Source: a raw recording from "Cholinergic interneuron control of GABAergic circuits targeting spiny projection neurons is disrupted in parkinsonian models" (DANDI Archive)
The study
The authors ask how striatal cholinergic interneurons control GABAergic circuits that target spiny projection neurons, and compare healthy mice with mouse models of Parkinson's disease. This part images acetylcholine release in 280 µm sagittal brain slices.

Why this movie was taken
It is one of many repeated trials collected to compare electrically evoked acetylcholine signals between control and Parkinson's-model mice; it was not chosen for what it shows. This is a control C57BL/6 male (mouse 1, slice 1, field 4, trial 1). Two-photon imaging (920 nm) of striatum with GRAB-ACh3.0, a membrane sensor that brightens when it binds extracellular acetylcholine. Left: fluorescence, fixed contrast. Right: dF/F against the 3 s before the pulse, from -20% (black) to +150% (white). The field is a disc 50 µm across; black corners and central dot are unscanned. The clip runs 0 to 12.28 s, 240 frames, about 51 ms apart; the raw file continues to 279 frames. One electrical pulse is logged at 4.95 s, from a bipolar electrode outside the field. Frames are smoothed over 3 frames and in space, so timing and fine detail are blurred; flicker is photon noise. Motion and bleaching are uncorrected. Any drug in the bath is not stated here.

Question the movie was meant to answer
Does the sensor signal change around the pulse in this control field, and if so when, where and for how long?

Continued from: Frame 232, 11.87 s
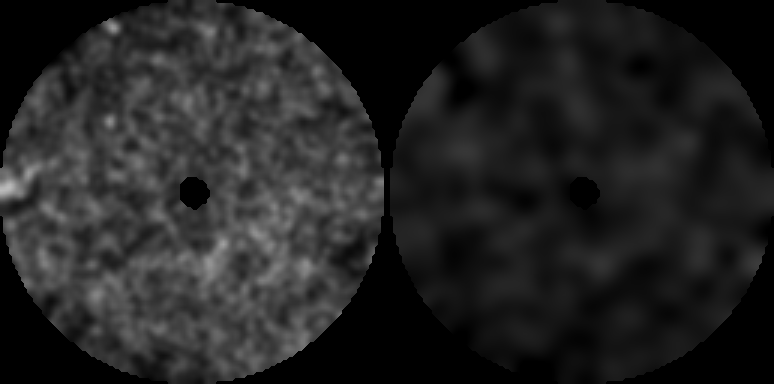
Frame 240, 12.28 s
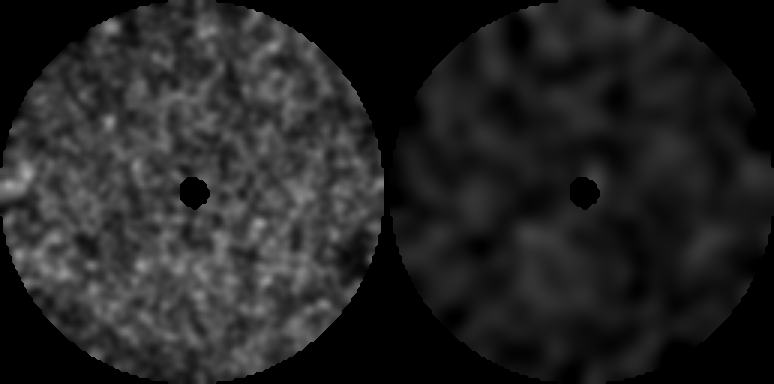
The striatal neuropil stays at rest to the end of the clip, about 7.3 s after the pulse, with no new acetylcholine release that stands out. Typical dF/F stays flat at about -4%, a small offset that slow bleaching explains. Patches at 12.23-12.28 s, including one touching the unscanned centre, reach only perhaps 15-25% and are scattered among equally strong dips; the last frame is grainier throughout, perhaps because fewer frames are averaged at the clip's end. The zone that brightened near 11.0 s does not clearly do so again, so a spontaneous release there remains plausible but rests on a single event.

Overall, one pulse evoked a volley from cholinergic axons across nearly the whole field: sensor signal peaked within about 0.1 s, halved about 0.25 s later, stalled near 20-25% from about 5.5 to 5.75 s, fell faster again from about 6.0 s, and reached baseline by roughly 2-2.4 s. Brief release and rapid hydrolysis fit the first part; the stall, strongest on the sensor-rich side, suggests further unsynchronised release or slow local clearance. One trial cannot show how reliable this is, or whether release has recovered.

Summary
Striatal cholinergic interneurons spread dense axons through the neuropil, and acetylcholinesterase quickly hydrolyses what they release. GRAB-ACh3.0 reports the extracellular transmitter and lags its clearance. From 0 to 4.83 s the neuropil showed no synchronous release, which fits either unsynchronised firing or near-silence. Around the pulse logged at 4.95 s, acetylcholine rose across almost the whole field. The sensor signal first appeared at 4.88-4.93 s, early probably because of frame smoothing and scan timing, and peaked near 77% dF/F at 5.04 s. It halved by about 5.29 s, stalled near 20-25% from about 5.5 to 5.75 s, still held about 16-18% at 5.9-6.0 s, then fell faster again, to about 4% at 6.53 s and baseline by about 7.0-7.3 s. The start suggests one brief axonal volley and rapid hydrolysis; the stall suggests further unsynchronised release or slow local clearance, strongest on the sensor-rich side. Neither spikes nor hydrolysis were measured. The dark pocket, probably a soma or vessel, responded little, and the bright edge structure did not respond. No second sharp volley followed. A confined rise at 10.94-11.25 s was probably spontaneous release, and the neuropil was otherwise quiet to 12.28 s.

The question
Yes, the sensor signal changes around the pulse. It rises within about 0.1 s across nearly all the neuropil, falls to half about 0.25 s after the peak, and reaches baseline about 2-2.4 s after the pulse. The frames at 4.88-5.04 s show the rise, 5.09-5.45 s the fast fall, 5.50-5.96 s the stall, and 6.0-7.3 s the final fall. The peak is nearly even, but the decay is slower on the sensor-rich side. The centre-first onset recurs in other control fields and probably reflects scan timing. Exact onset and fine location are answered only partly, because smoothing, scan timing and noise blur both; landmarks stayed in place, so in-plane movement is not a concern. The movie cannot show that the release requires axonal spikes, how reliable it is, or how control and Parkinson's-model tissue differ.

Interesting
1. The decay stalled for roughly 0.4 s and then sped up again, unlike pure sensor unbinding and unlike three other control fields, which were at about 5% or less by 5.91 s when this one held 18%. Rebound firing after a brief pause could supply the extra acetylcholine (a spike in one interneuron can pause its neighbours, often followed by faster firing, PMC7547109). Confidence: moderate for the stall, low for its cause. Test: repeat trials here while recording interneuron spikes, and block GABA-A receptors.

2. Acetylcholine peaked almost evenly but lingered unevenly. A patch about 9 µm from the unscanned centre held about 72% until 5.24 s, and a bright punctum present before the pulse still held about 37% at 6.06 s. These may be clusters of release sites or places of slow clearance. Confidence: moderate, because the pattern kept its place throughout the decay. Test: average unsmoothed trials, and partly inhibit acetylcholinesterase.

3. A zone about 10 µm across brightened at 10.94 s and faded within about half a second, centred about 5 µm from the patch that led the evoked response. One axon, or a few, may have released spontaneously. Confidence: moderate, since it far exceeded the flicker and landmarks did not move, but it happened once. Test: record longer, with tetrodotoxin and a binding-dead sensor.

